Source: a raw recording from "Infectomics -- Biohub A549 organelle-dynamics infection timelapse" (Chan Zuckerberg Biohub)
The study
Live human A549 lung adenocarcinoma cells carrying fluorescent reporters are filmed by light-sheet and label-free microscopy, with or without virus, to follow organelles during infection. With this marker there are 16 Zika fields (well B3) and 4 uninfected fields (well A3). Fields of one well may overlap and are not independent replicates.

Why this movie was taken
It is one of the Zika fields (MOI 5), not chosen for what it shows; it may be uneventful. Left: fluorescence, green = TOMM20 (mitochondria), magenta = pAL17 (viral infection reporter). TOMM20 is inferred from the plate name and signal pattern; the archive labels every well G3BP1. From general knowledge, not the record, such flavivirus sensors are anchored in the endoplasmic reticulum and move into the nucleus once cut by the viral protease. Right: label-free phase of the same field, one plane. 67 frames, 30 min apart, 3 to 36 h after infection (taking the archive's time as that of the first frame); 0.227 µm per pixel. Fluorescence is a projection that may miss part of the cells' depth, at gamma 0.7 and fixed contrast; bright parts can saturate. Bleaching, drift and focus are uncorrected.

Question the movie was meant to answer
Do the reporter's distribution, the mitochondria and the cells' shape or number change over this period, and if so when and in which cells?

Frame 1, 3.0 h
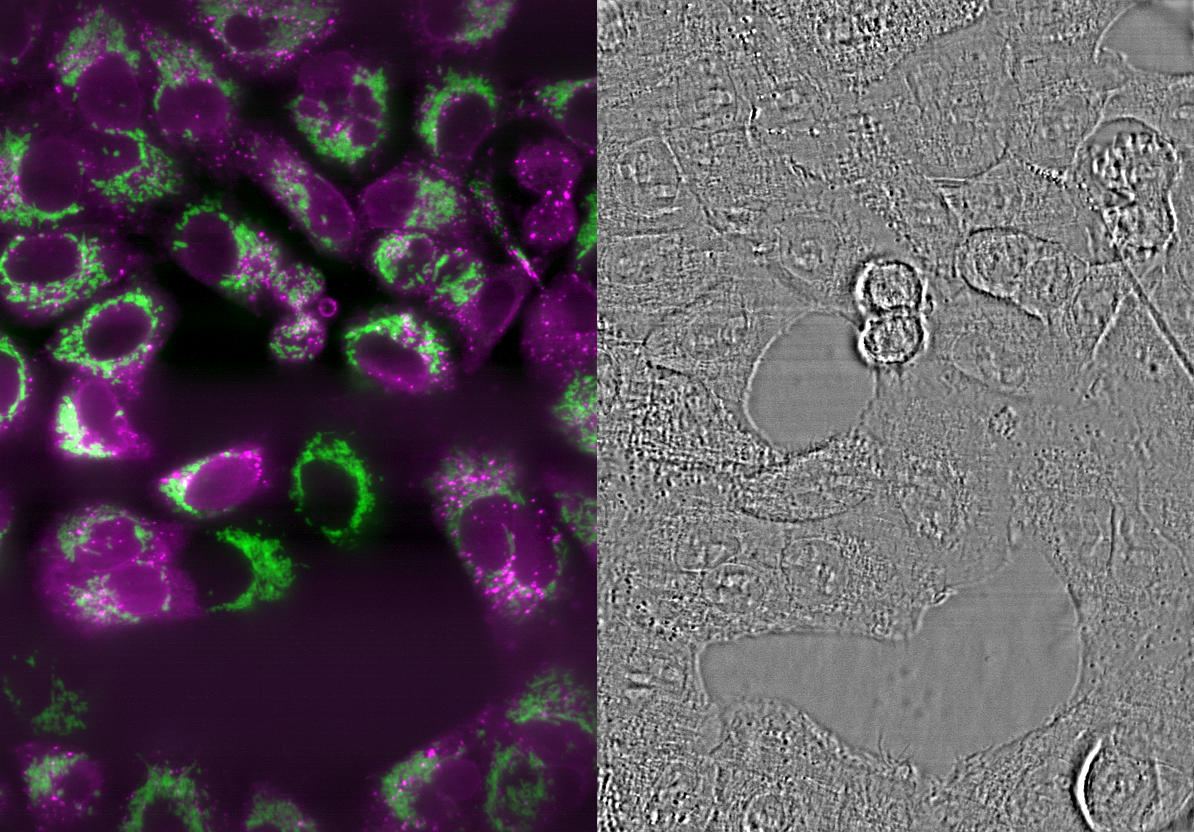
These A549 cells form a loose epithelial sheet with cell-free gaps, and the experiment asks whether Zika virus remodels them. In other work, flaviviruses enter by endocytosis, translate their polyprotein at the endoplasmic reticulum (ER) and replicate in rearranged ER membrane. If pAL17 works like similar sensors, viral NS2B-NS3 protease would cut it off the ER and the freed reporter would collect in nuclei; with one such sensor, dengue infection gave nuclear signal from about 8 h (PMC9640912). TOMM20, on the outer mitochondrial membrane, reports on the organelles that power the cell and host antiviral MAVS signalling.

At 3 h most cells look healthy: they are flat and spread, with nucleoli visible in phase, and their mitochondria form short tubules and threads around the nucleus, often massed on one side. Reporter level differs widely between cells, and two neighbours above the large gap have almost none, so they could be infected without showing it. Many cells carry reporter puncta, perhaps in lysosomes or aggregates, and several show a haze over the nucleus. Uninfected cells carry the same puncta and haze, so neither marks infection, which must be judged by a rise within each cell. A rounded pair beside the smaller gap, both with mitochondria, may be finishing division; a granular, reporter-speckled pair with little TOMM20, joined at a narrow waist, may be in late cytokinesis with blebbing, or dying.

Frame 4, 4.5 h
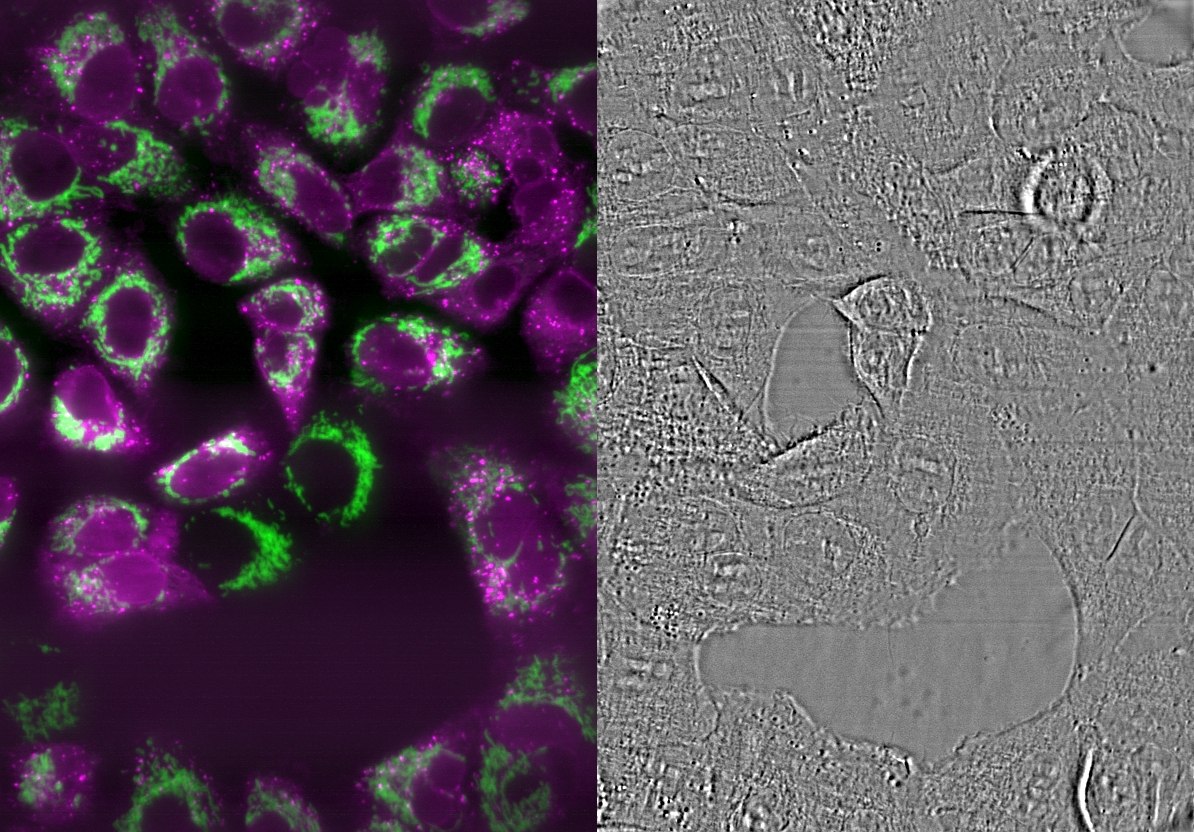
The rounded pair beside the smaller gap has completed mitotic exit, as suspected: two compact cells, still round at 3.5 h, flatten by 4.0 h and by 4.5 h are spreading along the gap, with mitochondria gathered around each nucleus and one daughter tapering into a protrusion. Regained adhesion and actin-driven spreading would do this within about an hour. So division, at least its end, proceeds in this Zika-exposed well.

The reporter-speckled pair also flattens and spreads from 3.5 h, each cell with its own dark nucleus, so these are very probably new daughters and not dying cells, though their low TOMM20 remains unexplained. Beside them a thin, stretched process carrying TOMM20 and pAL17 shortens, and by 4.0–4.5 h a compact cell with punctate mitochondria lies in its place; it has probably retracted, though division or detachment is possible.

In the elongated cell above the large gap, mitochondria redistribute from one pole to surround the nucleus, probably by motor transport. Elsewhere the network stays tubular. No nucleus shows a clear reporter rise, and the two reporter-poor cells stay dark, so protease activity is not yet evident.

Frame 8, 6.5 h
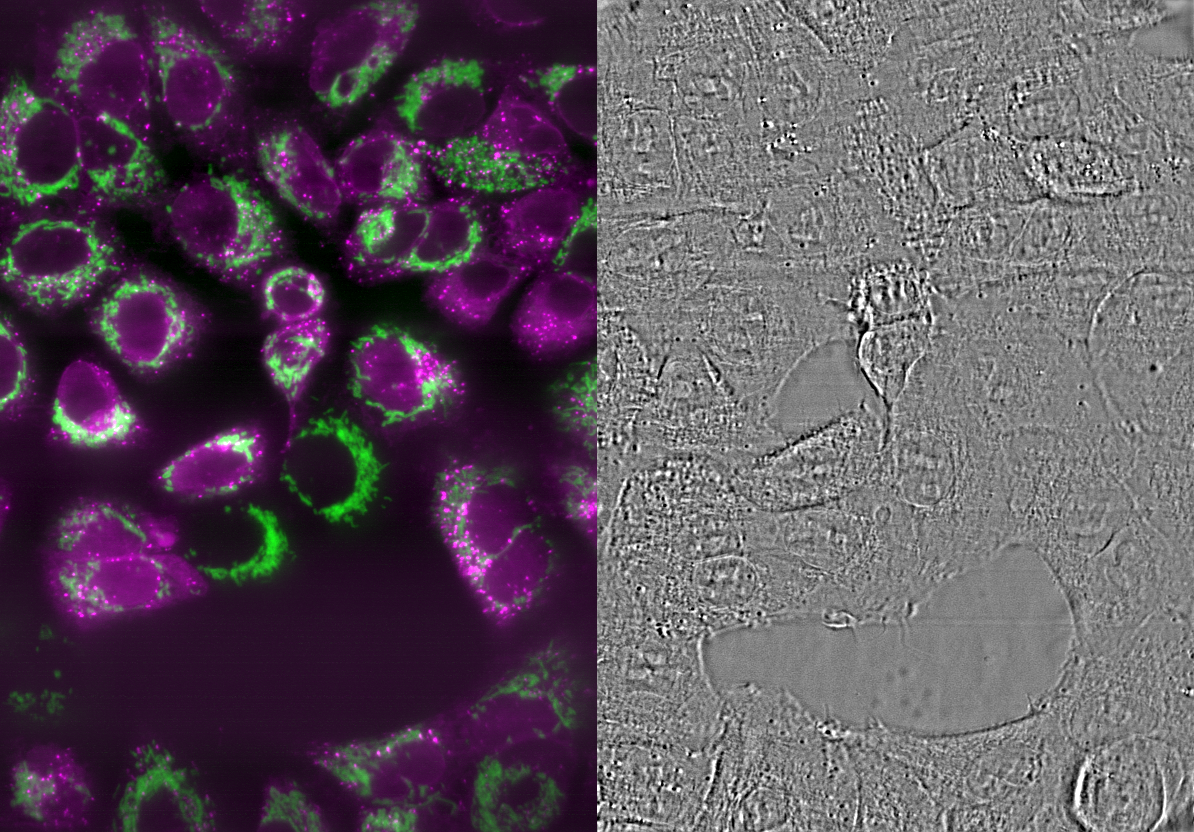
The two daughters beside the smaller gap stop spreading and abruptly contract. Up to 6.0 h they broaden, keeping threadlike mitochondria; by 6.5 h the upper one has rounded, with its mitochondria drawn into a tight ring around the nucleus and a rough, high-contrast surface in phase, while its sister narrows onto a thin tail. A change within 30 min suggests actomyosin contraction with loss of adhesion. This could be transient retraction during migration or the start of blebbing and death; re-spreading would separate them. Nothing yet ties it to virus.

The rounded cell with punctate mitochondria instead flattens and elongates from 5.0 to 6.5 h without visibly dividing in this interval, making detachment unlikely; its mitochondria stay short. The smaller gap shrinks as bordering cells advance. In the closely apposed pair to its right, one cell gathers its mitochondria into a compact knot, probably by motor transport. Elsewhere networks remain tubular, nuclear reporter shows no sustained rise, and the reporter-poor cells stay dark, so protease activity is still not evident.

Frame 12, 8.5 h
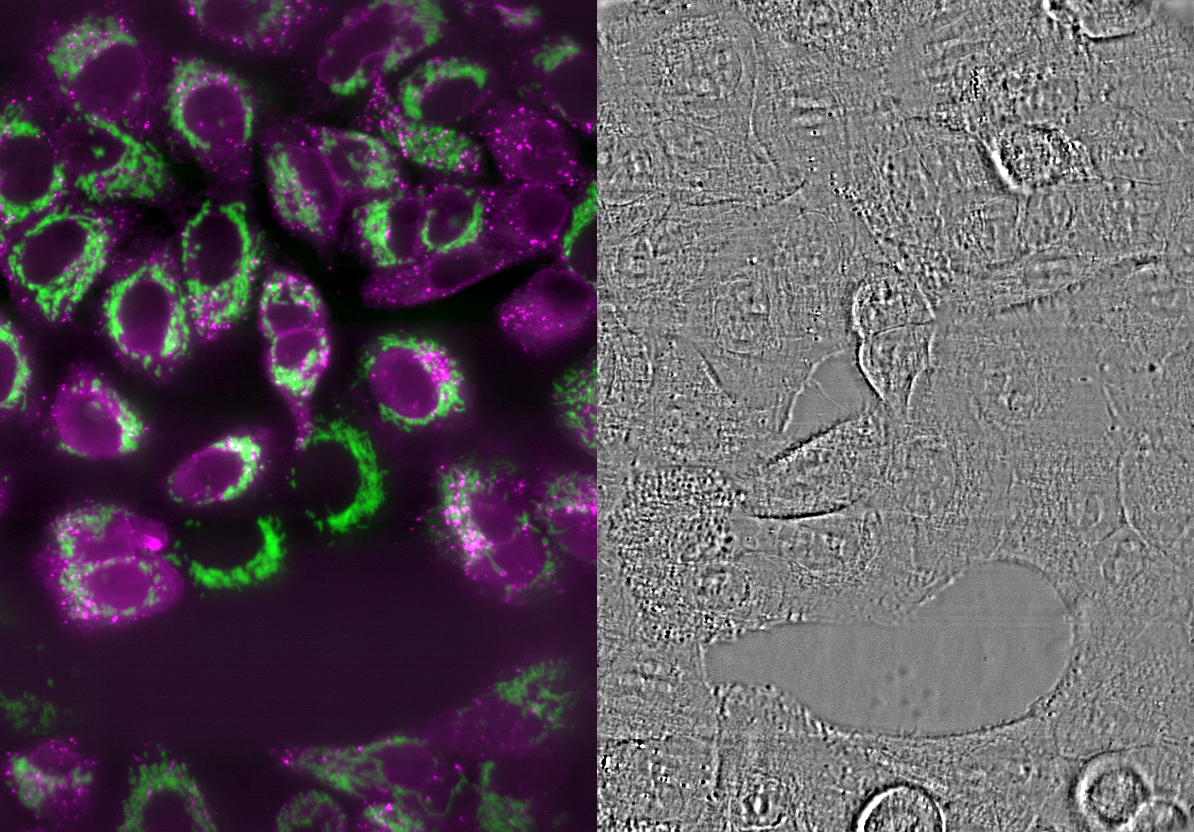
The two contracted daughters re-expand, so their rounding was at least partly reversible. By 7.0 h the upper one is already loosening from its tight ring, and by 8.5 h both lie pressed together with threadlike mitochondria and intact nuclei, though still compact, so whether they will fully re-spread is open. The cell with punctate mitochondria now contracts into a compact oval from about 7.5 h; stress or early mitosis could explain this.

Division probably continues elsewhere: at the lower right edge a cell rounds fully by 7.5–8.0 h, and two round bodies touch there at 8.5 h. A cell at the top edge rounds, then blebs vigorously at 8.0 h, which fits either cytokinesis or apoptosis.

In the reporter-rich pair left of the two dark cells, pAL17 condenses into a clump outside the nuclei from 7.0 h, perhaps aggregated or folded ER, and the cytoplasm looks more granular in phase. No nucleus shows a sustained reporter rise, and one migrating cell's nucleus even darkens, suggesting its haze was overlying ER. Protease activity remains unshown.

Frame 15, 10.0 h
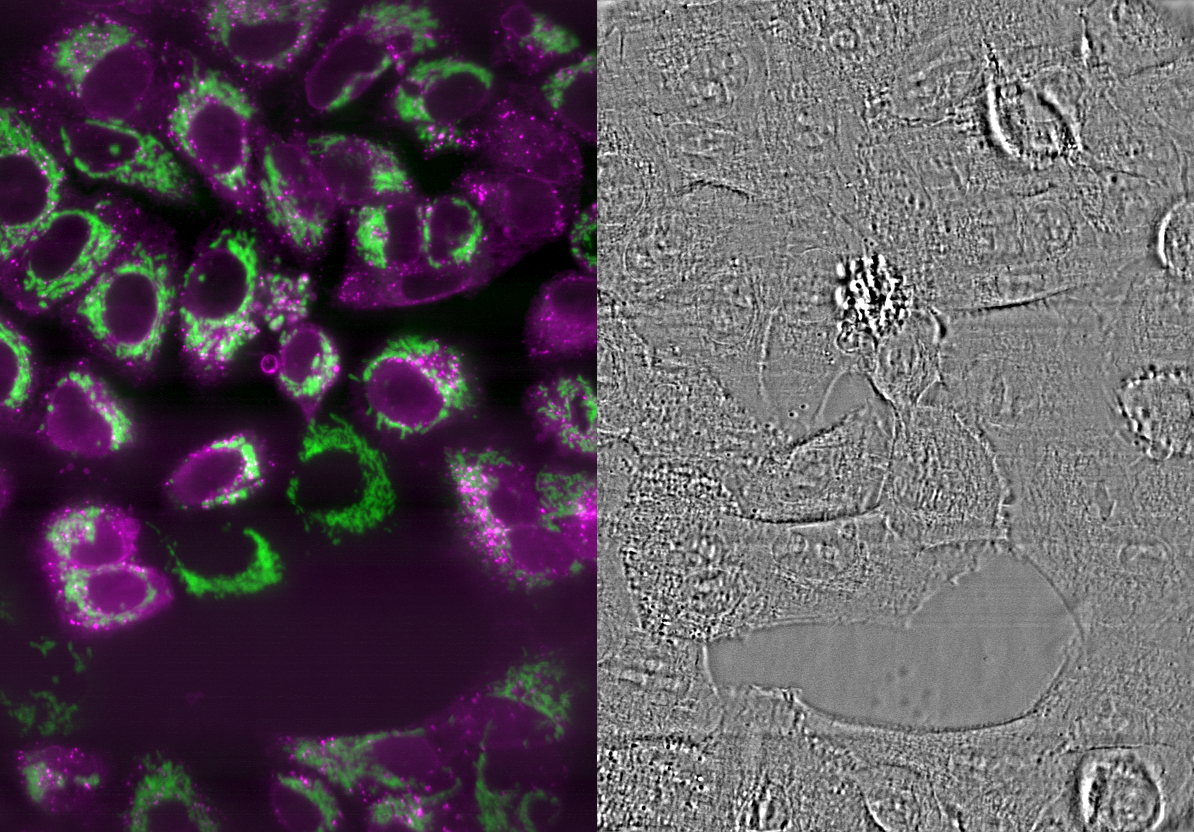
The upper of the two contracted daughters dies, probably by apoptosis, so its partial recovery did not last. At 9.0 h it still has a ring of mitochondria around its nucleus. By 9.5 h it is a cluster of high-contrast blebs holding TOMM20 and pAL17 fragments, with no recognisable nucleus. Caspase-driven actomyosin contraction could break a cell up this fast. Its sister survives, compact and tethered by its tail; a small pAL17-rimmed vesicle beside it at 10.0 h may be a bleb or apoptotic debris. The cell died without an evident nuclear reporter rise, so nothing ties this to virus.

The nearby reporter-poor cell spreads, its mitochondria loosening from a crescent to a wider network around the nucleus. At the lower edge, rounded cells start to flatten, while one at the right edge rounds with a beaded margin, perhaps for mitosis or blebbing. The cell with punctate mitochondria stays compact with a beaded rim, as it has since 7.5 h, so brief mitotic rounding is less likely than stress.

The pAL17 clump in the left pair disperses by 9.5 h, favouring folded ER over aggregate. Protease activity remains unshown.

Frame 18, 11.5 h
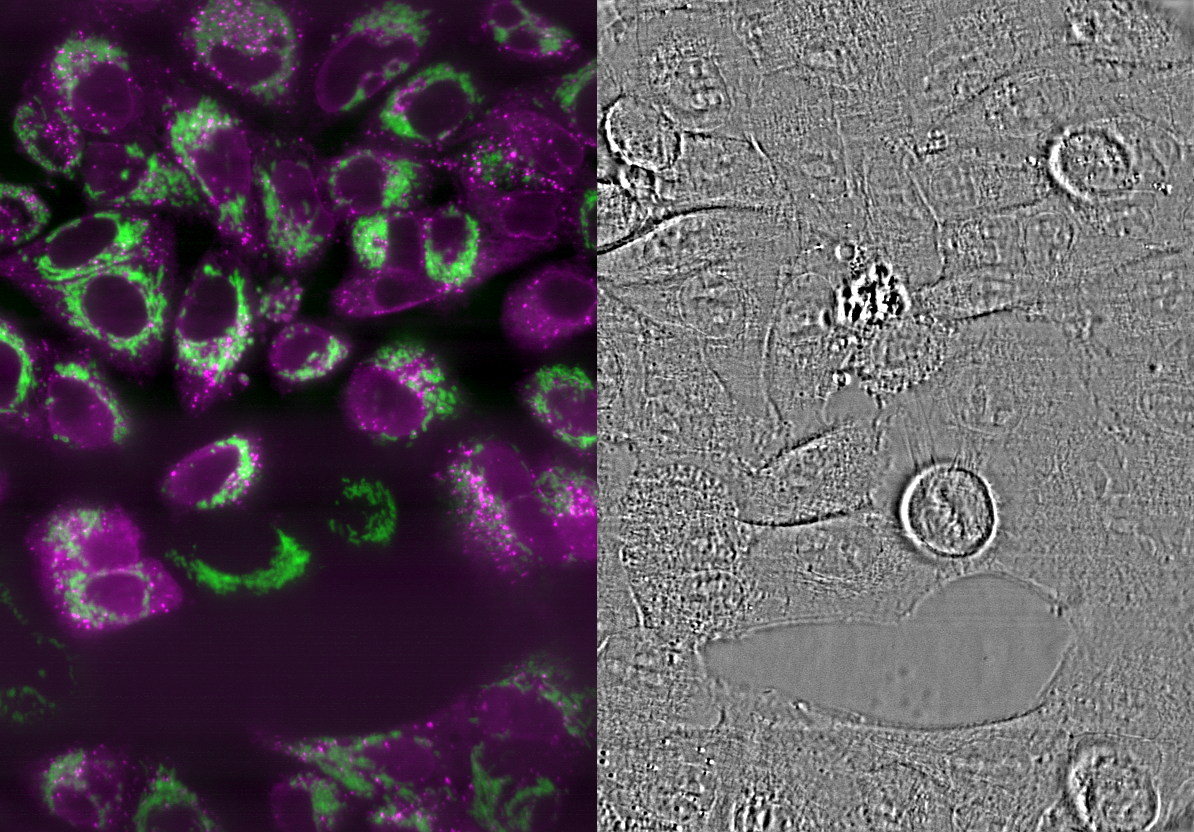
The reporter-poor cell above the large gap enters mitosis. Flat at 10.0 h, it is spherical by 10.5 h, with retraction fibres still anchoring it and a bar across its centre in phase that is very probably the metaphase plate. Its mitochondria break into short pieces in a ring around the chromosomes; in other cells, CDK1-driven Drp1 fission does this to share them between daughters. The dimmer TOMM20 may only mean the tall cell exceeds the imaged depth. It has not divided by 11.5 h, a wait of about an hour that is not clearly abnormal.

At the left edge another cell rounds by 11.0 h, with mitochondria excluded from its centre, and two bodies lie there at 11.5 h, probably daughters. At upper right the compact cell with punctate mitochondria shifts sideways and rounds up more smoothly, now about four hours after it contracted, so stress or loose attachment fits better than mitosis. The beaded right-edge cell flattens again, making death unlikely.

The apoptotic remnant loses fluorescence, while its sister releases its tail and stays intact. No nucleus shows a sustained pAL17 rise, so cycling continues without evident protease activity.

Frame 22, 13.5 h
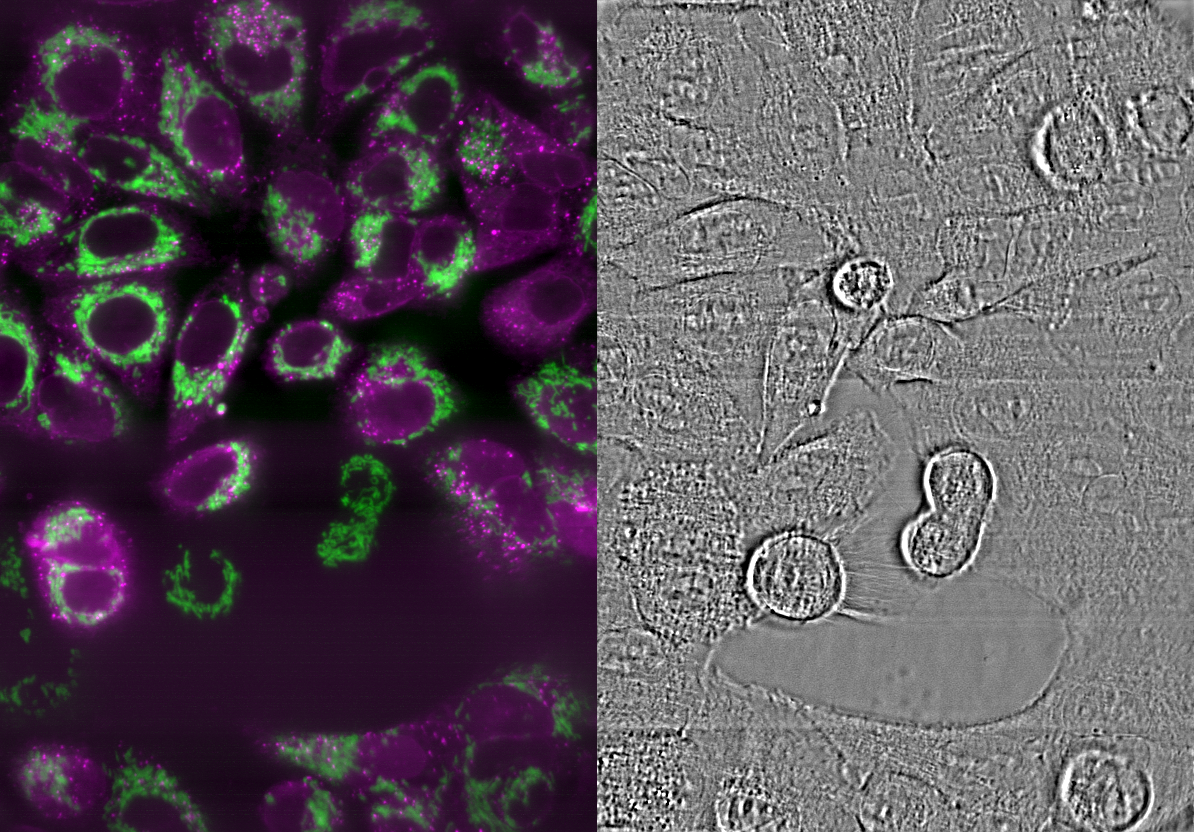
The reporter-poor cell above the large gap starts to divide but its furrow does not hold. It still has its metaphase plate at 12.0 h, lies elongated at 12.5 h with mitochondria around two clear areas, probably separated chromosomes, and pinches into two blebbing lobes at 13.0 h. By 13.5 h it is a smooth dumbbell whose neck has widened, with short mitochondria filling the bridge. Its spindle checkpoint was probably satisfied, about 1.5–2 h after rounding, yet abscission has not happened and the furrow may be regressing.

Its reporter-poor neighbour, flat until 12.5 h, rounds by 13.0 h, its TOMM20 crescent becoming a broken ring and retraction fibres still anchoring it. It is probably entering mitosis too; the two could be sisters.

The left-edge pair flattens by 12.0 h, supporting division. The upper-right cell with punctate mitochondria has now been compact for about six hours without dividing, so stress or arrest is likely.

The apoptotic remnant condenses into a smooth sphere, while its surviving sister redistributes mitochondria around a darkening nucleus. The reporter-rich left pair contracts and brightens, probably because it thickens. Protease activity remains unshown.

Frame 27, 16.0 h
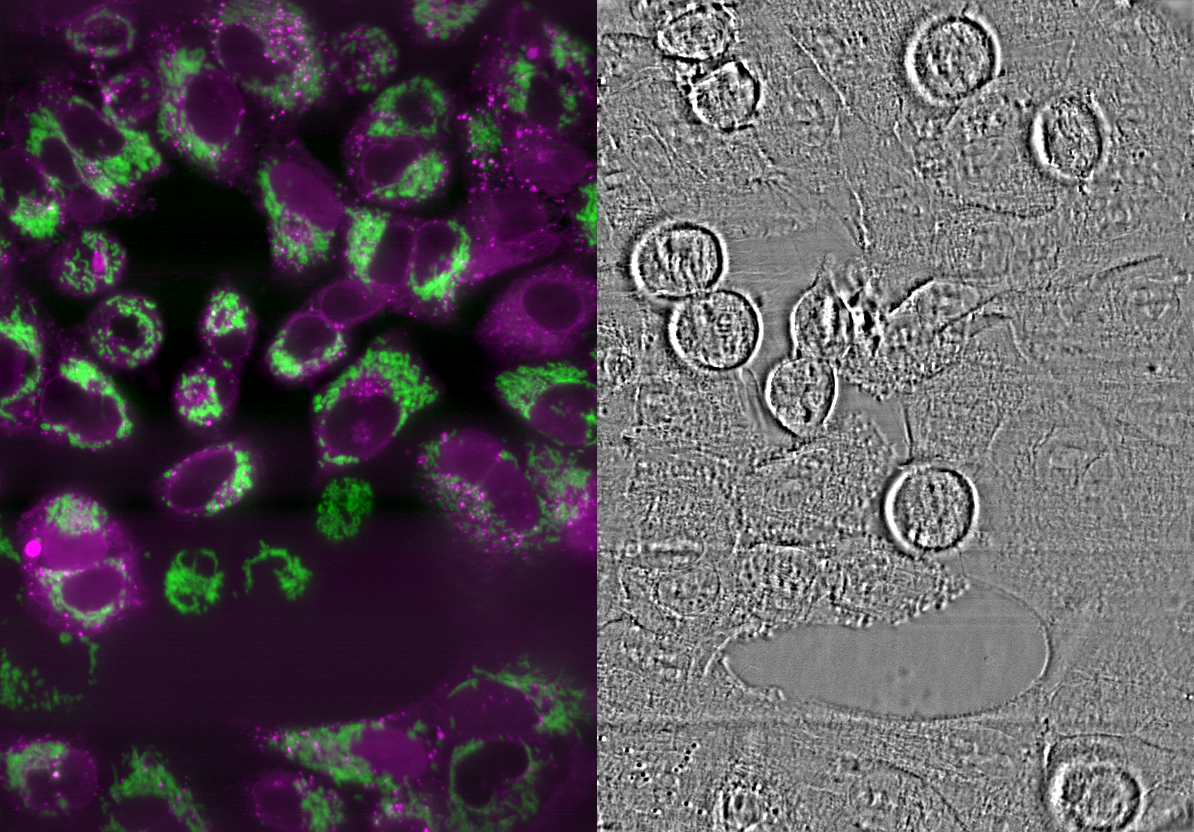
A cluster of cells enters mitosis within about two hours, so the cell-cycle machinery still works in this well. The elongated cell by the smaller gap rounds by 15.0 h, splits by 15.5 h, and its mitochondria regather in two daughters. Its two left neighbours round together by 15.5 h, withdrawing from the sheet, and a top-left cell rounds and divides by 16.0 h. pAL17 briefly marks a central bar in the elongated cell (15.0 h) and in one neighbour (16.0 h), probably reporter near aligned chromosomes or spindle membranes, not proof of cleavage.

The second reporter-poor cell elongates at 15.0 h, blebs at its poles and yields two spreading daughters. The first fails cytokinesis: its two lobes merge by 14.0 h and it remains one sphere, as furrow regression would produce.

The viral sensor begins to shift. From about 14 to 16 h pAL17 rises above the cytoplasm in a few nuclei: one above the smaller gap, one in the elongated cell below the large gap, one in a large cell right of the smaller gap, and one of the TOMM20-poor sisters at the right, up by half since 13.5 h while the other sister stays dark. This could be early cleavage; persistence must confirm it. The upper-right cell has been compact for over eight hours, consistent with stress or arrest.

